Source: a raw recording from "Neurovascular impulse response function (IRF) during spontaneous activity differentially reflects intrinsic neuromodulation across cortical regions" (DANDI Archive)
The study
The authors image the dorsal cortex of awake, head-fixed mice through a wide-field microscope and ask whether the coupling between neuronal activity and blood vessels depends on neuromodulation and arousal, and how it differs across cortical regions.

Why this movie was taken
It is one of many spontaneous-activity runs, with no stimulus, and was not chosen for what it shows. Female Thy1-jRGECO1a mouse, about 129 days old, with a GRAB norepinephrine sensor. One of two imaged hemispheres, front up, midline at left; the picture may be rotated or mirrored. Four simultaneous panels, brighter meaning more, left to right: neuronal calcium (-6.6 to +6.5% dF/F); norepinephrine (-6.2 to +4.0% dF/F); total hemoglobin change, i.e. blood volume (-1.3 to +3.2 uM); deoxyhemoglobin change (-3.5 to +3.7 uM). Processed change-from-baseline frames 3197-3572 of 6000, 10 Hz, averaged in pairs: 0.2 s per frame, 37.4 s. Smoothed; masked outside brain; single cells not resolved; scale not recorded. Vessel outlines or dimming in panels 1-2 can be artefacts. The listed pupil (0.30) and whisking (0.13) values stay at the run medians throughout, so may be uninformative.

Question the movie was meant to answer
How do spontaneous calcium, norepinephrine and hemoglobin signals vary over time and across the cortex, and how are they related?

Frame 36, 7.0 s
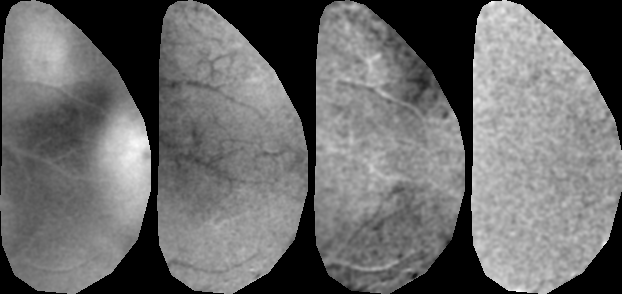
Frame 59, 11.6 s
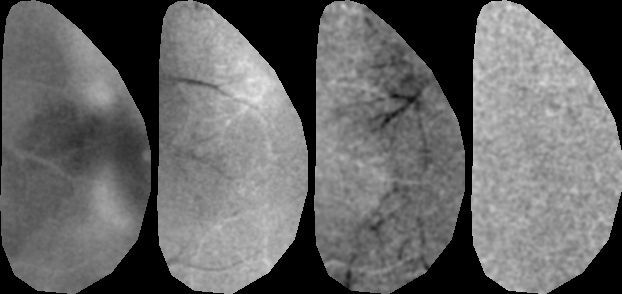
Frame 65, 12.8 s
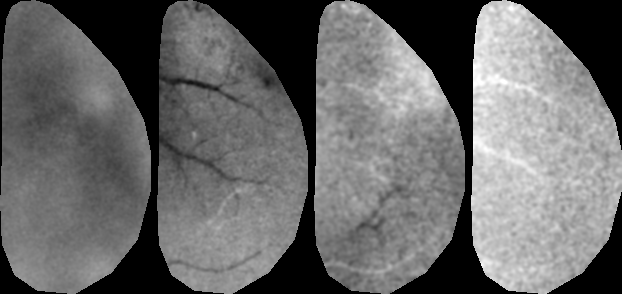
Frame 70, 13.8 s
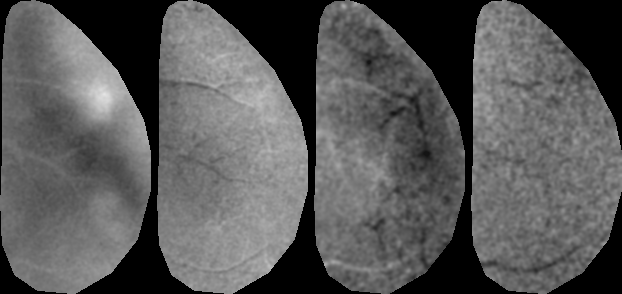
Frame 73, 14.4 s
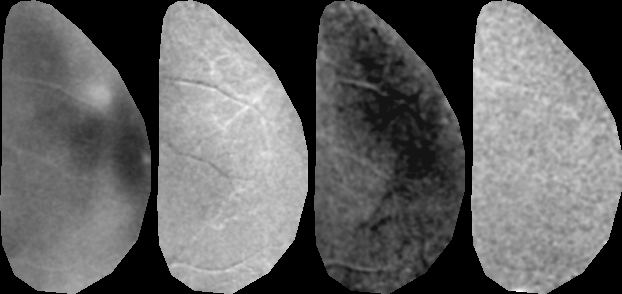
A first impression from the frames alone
Arterial trees switch from narrower to wider than baseline around 22-24 s, in two separate territories. Seen: from about 4 to 15 s the branching anterolateral and posterior vessels repeatedly have less blood than the tissue around them (4.2, 5.2, 8.4, 11.6, 13.8, 15.0 s). From 24.4 s to the end the same trees, or trees in the same territories, mostly have more (24.4, 26.6, 31.8, 33.8, 37.4 s). The large veins do not show this single switch. Local firing does not explain it, because posterior arteries stay wide through quiet periods. Calcium and norepinephrine baselines drift down over the same interval. Inference: this is a slow loss of arterial tone, perhaps as arousal falls after the opening bout. Pial dilation in drowsiness and NREM sleep is known from other work. Alternatives are slow baseline drift confined to vessels, or a lasting small brain shift.

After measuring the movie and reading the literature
Brain surface arteries slowly fill at rest
In one 37-second clip from one mouse, 10 of 11 measured artery branches on the brain surface went from holding less blood than the tissue beside them, relative to the run's baseline, to holding more: gradually at the back, with strong swings at the front, and for a reason this clip cannot settle.

Arteries on the brain surface set how much blood reaches the cortex; their muscle tone depends on local activity and arousal chemicals such as norepinephrine. The first reader saw two artery trees change from darker to brighter than their surroundings in the blood-volume panel.

What cannot be tested here comes first: arousal (the pupil trace is constant), artery diameter, blood pressure and the rest of the run. The cause is therefore open.

The change itself is real. On held-out frames 10 of 11 branches invert. With masks drawn only from early dark pixels, 17 of 18 segments rise and 12 of 18 end above tissue. Displaced masks change by at most 0.10 uM against 0.82 for the posterior tree. Trunk profiles turn from dips to peaks at the same pixels, and vessel displacement does not account for the trend. The artery itself gains blood, the gain is oxygenated, and large veins stay flat or fall.

The timing claim is wrong. The posterior tree fills gradually, its branches crossing zero between 15 and 30 s. The anterolateral tree swings every 3-6 s, reaching zero by 3 s and dipping again near 22, 28 and 36 s.

Nearby calcium falls while arteries fill. Norepinephrine also falls, but its panel contains hemoglobin leakage. After correcting it the correlation is only -0.52; norepinephrine from unrelated movies reaches -0.44, and short-term correlations have the wrong sign. Elapsed time alone fits best. Slow calcium power does not rise, so drowsiness is unsupported.

In the same mouse's other run, 11 of 11 branches are narrow mid-clip and recover later, yet none passes tissue level. Full inversion thus repeats in 0 of 5 movies. In four other mice 21 of 33 branches change sign between the same windows, but none rises steadily, against 7 of 11 here; those masks are crude.

Could processing produce it? Pair averaging and smoothing cannot reverse a vessel's sign, and linear display scaling does not. The sign is, however, relative to the run baseline, so 'narrower' and 'wider' are not absolute. Cutting 37 s from 10 minutes could make one limb of a slow cycle look like a lasting change; that is untested.

My reading: slow arterial filling, probably dilation, after an active moment, with ordinary vasomotion on top. Slow, state-dependent pial dilation is published with direct diameters (PMC9941497; PMC7758068), and the source abstract names norepinephrine-associated vasoconstriction. The paper was not found. What remains new is one wide-field example.

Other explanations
1. Recovery from, or slow phase of, spontaneous vasomotion without a state change: about 40%. For: time explains 91%, sign changes between windows are common (21 of 33 branches in other mice), the excerpt may catch one limb of a slow cycle. Against: both trees drift the same way; no other clip has so steady a rise (0 of 33 v 7 of 11). Untested: full run.
2. Entering drowsiness/NREM sleep: about 10-15% (a subset of the arousal account). For: NE falls; NREM pial arteries oscillate and dilate in print. Against: 0.1-0.5 Hz calcium power falls 1.22 to 0.72 and 0.5-1.5 Hz stays about 0.6; pupil and whisking traces constant and uninformative.
3. Processing or baseline drift confined to arteries: about 10%. Against: veins and displaced tissue masks do not share it; branches cross at different times.
4. Brain shift or focus change: under 5%. Artery dipole term 0.2% of variance; vein displacement is at about 0.45-0.55 Hz without the trend; symmetric profiles.
5. Local neuronal drive: under 10%. Correlations with nearby calcium are negative at every lag. That rules against simple excitation, not against unimaged interneurons.
6. Blood pressure or CO2: about 10%, unmeasured.

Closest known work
Nearest: PMC9941497 (opened by passage): two-photon pial artery diameters across sleep; very-low-frequency (0.1-0.3 Hz) swings in NREM, dilation in REM, constriction on awakening. Same: slow state-linked pial tone plus oscillation. Differs: staged sleep, true diameters, no NE imaging. Left as new: only the wide-field, two-territory example in an unstaged resting mouse with simultaneous NE.
PMC7758068 (opened by passage): HbT and arteriole dilation in NREM and REM; REM dilation ramps over tens of seconds. Differs: sleep staged; diameters measured.
PMC11209646 (opened by passage): wide-field hemodynamics and arousal; discusses NE reducing vessel diameter. No artery-tissue contrast in passages read.
PMC12692548 (opened by passage): review of LC-norepinephrine-driven slow arterial vasomotion in sleep.
PMC11931294 (opened by passage): HbT by vessel compartment in locomotion; early fall is in draining and meningeal veins.
PMC7556878 (not opened, abstract only): basal arterial diameter and nNOS neurons.

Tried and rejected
- Single switch at 22-24 s: posterior ramps, anterior crosses zero repeatedly.
- Different vessels early and late: mostly rejected by independent masks (12 of 18 end positive; 10 of 13 started negative) and by profiles.
- Chance or local tissue texture: rejected by displaced masks.
- Motion; tissue changing instead of artery; simple local calcium drive: rejected.
- Norepinephrine as shown cause: not supported after leakage correction and unrelated-movie controls.
- Inverse NE outlines as independent evidence: rejected as likely hemoglobin leakage.
- Rising slow calcium power as a drowsiness sign: not found.
- Automatic artery masks in other mice pick mainly bout-related dilation and, in rec_16124027, edge doublets: weak controls.

